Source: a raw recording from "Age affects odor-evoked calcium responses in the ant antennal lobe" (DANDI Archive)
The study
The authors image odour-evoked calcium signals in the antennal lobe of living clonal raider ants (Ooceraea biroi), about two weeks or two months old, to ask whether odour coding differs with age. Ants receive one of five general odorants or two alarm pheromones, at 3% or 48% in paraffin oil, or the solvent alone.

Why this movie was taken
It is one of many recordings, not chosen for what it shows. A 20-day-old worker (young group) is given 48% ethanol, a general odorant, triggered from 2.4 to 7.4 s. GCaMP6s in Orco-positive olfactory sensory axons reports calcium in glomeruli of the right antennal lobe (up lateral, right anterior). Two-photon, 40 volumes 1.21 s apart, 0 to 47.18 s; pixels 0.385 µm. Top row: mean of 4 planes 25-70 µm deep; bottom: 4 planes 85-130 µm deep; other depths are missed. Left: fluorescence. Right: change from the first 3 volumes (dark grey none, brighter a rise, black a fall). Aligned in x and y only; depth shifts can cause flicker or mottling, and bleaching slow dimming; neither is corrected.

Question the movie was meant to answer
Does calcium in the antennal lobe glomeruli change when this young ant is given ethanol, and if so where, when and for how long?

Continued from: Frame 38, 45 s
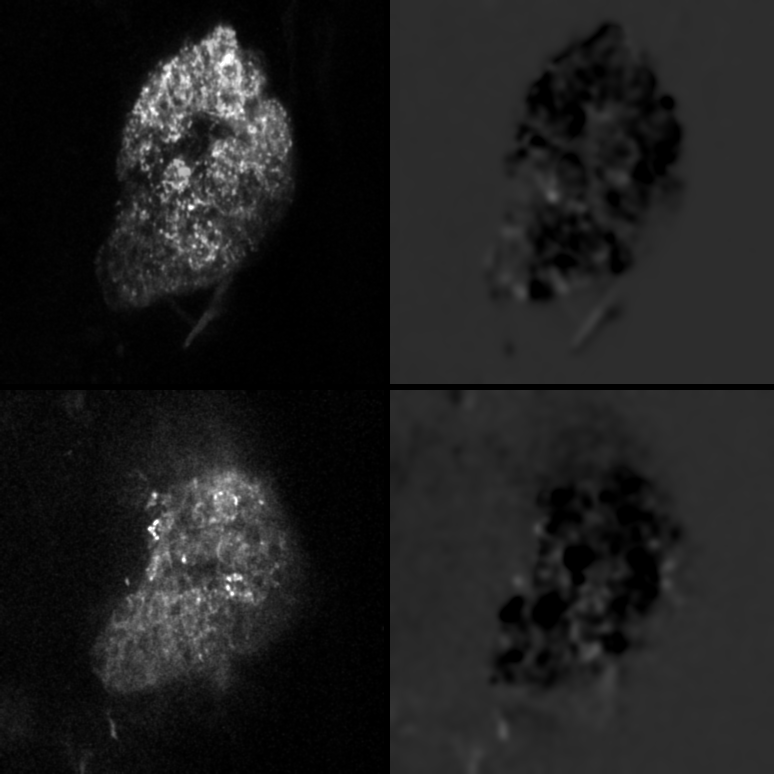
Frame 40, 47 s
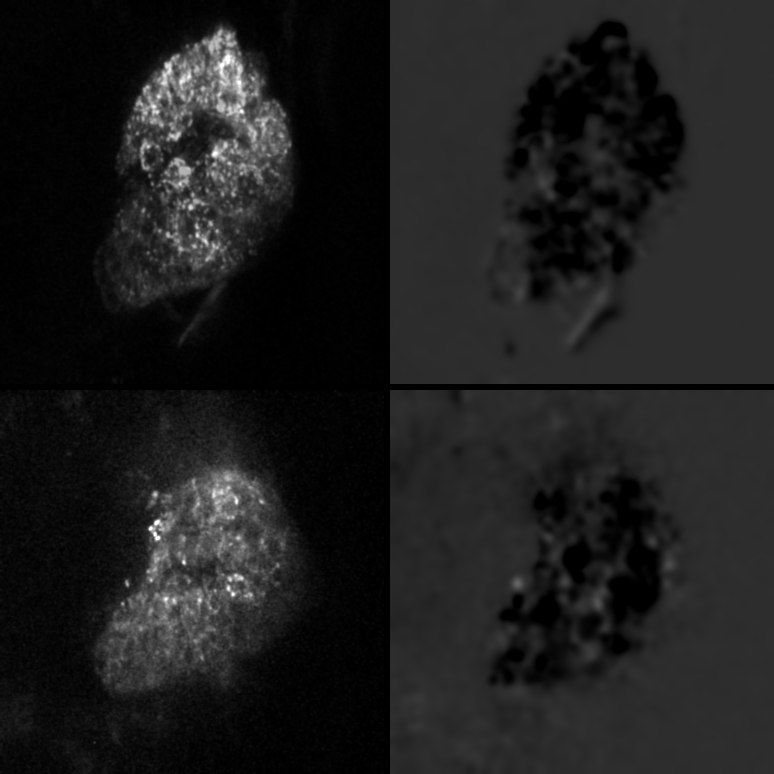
The sensory terminals end the recording with no convincing late calcium response, almost 40 s after the trigger closed. The faint rise medial to the early response site shrinks at 46 s and largely fades by 47 s. As it fades, the small ring of posterior-edge terminals reappears, losses deepen across the shallower lobe and the lateral tip darkens. The deep medial process is gone at 46 and 47 s. Together these fit another depth shift better than a burst of firing or sudden inhibition.

Over the whole trial, the best candidate for an ethanol response is one compact posterior-edge glomerulus: it rises from about 6 s, peaks near 8 s at about 33% and remains detectable to about 16 s, with faint traces until 23 s. A deep lateral spot is a second, weaker candidate: it starts at about 6-7 s, peaks near 32% at 16 s and fades by 33 s. In another recording of this ant given the same ethanol, the same posterior-edge site rises from 6 s to about 18% by 10 s, and a spot close to the deep one rises from 7 s. That makes an ethanol response more likely, but both recordings share similar slow tissue drift. Unsampled glomeruli could also have responded, and without a solvent trial the link to ethanol remains probable rather than proven.

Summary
Olfactory sensory neurons detect odour with receptors that include Orco, and carry spikes along their axons into glomeruli of the antennal lobe. There, calcium entering the terminals triggers transmitter release, and GCaMP6s reports that presynaptic calcium. Before ethanol, the terminals held resting calcium, outlining many glomeruli without any standing out as active. From about 6 s, 3.6 s after the trigger, one compact site about 8 µm across, on the posterior edge of the shallower lobe, brightened. It peaked at about 33% near 8 s, was still raised at 13 s, nearly vanished at 15 s, returned at 16 s and was a faint trace by 21-23 s. Measured against surrounding terminals its decline was smoother, so the dips are mostly movement laid over ethanol clearance, calcium removal and slow indicator decay. Two small deep lateral spots began to brighten at about 6-7 s. One was low by 18 s; the other peaked at about 32% at 16 s and faded by 33 s, in tissue where terminals also shifted. Losses spread through both depths, waxing and waning as fibres outside the lobe appeared and vanished, and both depths dimmed by about 15-20% by 21 s and little more after that. Movement, with some bleaching, explains them better than inhibition. Rises after 23 s, in a small shallow group and on the deep posterior edge, are probably displaced terminals.

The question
Probably yes. Calcium rises in one posterior-edge glomerulus, about midway between the lateral and medial ends of the shallower lobe. The rise runs from about 6 to 16 s, is strongest at 8 s, and leaves traces until 23 s; it is absent at 33 s. Later volumes with closely similar surrounding tissue do not show it, which favours activity over depth movement, although movement leaves its size and end uncertain. A deep lateral spot, from about 6-7 s to about 30 s, is a possible second, slower response. In another recording of this ant with the same ethanol, the same posterior-edge site rises from 6 s, by about 18% at 10 s, and is back near baseline by 15 s; a spot within about 5 µm of the deep one rises from 7 s and is gone by about 24 s. Because the two recordings share similar slow drift, this supports but does not prove the deep response. In a propionic acid trial of this ant neither site rises clearly after the odour, but larger drift makes that a weak comparison. The widespread losses do not establish inhibition. Without a solvent trial, and with depths unsampled, ethanol is the probable rather than the proven cause.

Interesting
1. The posterior-edge rise outlasts the 5 s trigger by more than 8 s. Receptors or axons may keep firing, or ethanol may linger. In carpenter ants many antennal-lobe responses also return to baseline over several seconds after the odour ends [PMC2841603], and in fruit flies receptor axons can carry odour-specific calcium after the odour [PMC5960692]. I am moderately sure of the persistence, not of its cause. Measuring ethanol at the antenna while recording antennal spikes, with repeated trials corrected for depth, would separate these.

2. Several glomeruli appear as rings of bright terminals around dim cores, such as the deep ring at 0 s and the posterior-edge ring at 47 s. Sensory input may be confined to the rim, leaving the core to other neurons. I am fairly sure of the rings, though depth alters their visibility. Co-staining sensory axons, projection neurons and synapses would test this.

3. The deep medial lobe loses granular terminal signal, mostly within the first 13 s, and remains smoother at 47 s. Resting calcium could have fallen, but displacement and bleaching are likelier. A calcium-insensitive red label in the same axons, with finer depth sampling and no-odour trials, would distinguish them.

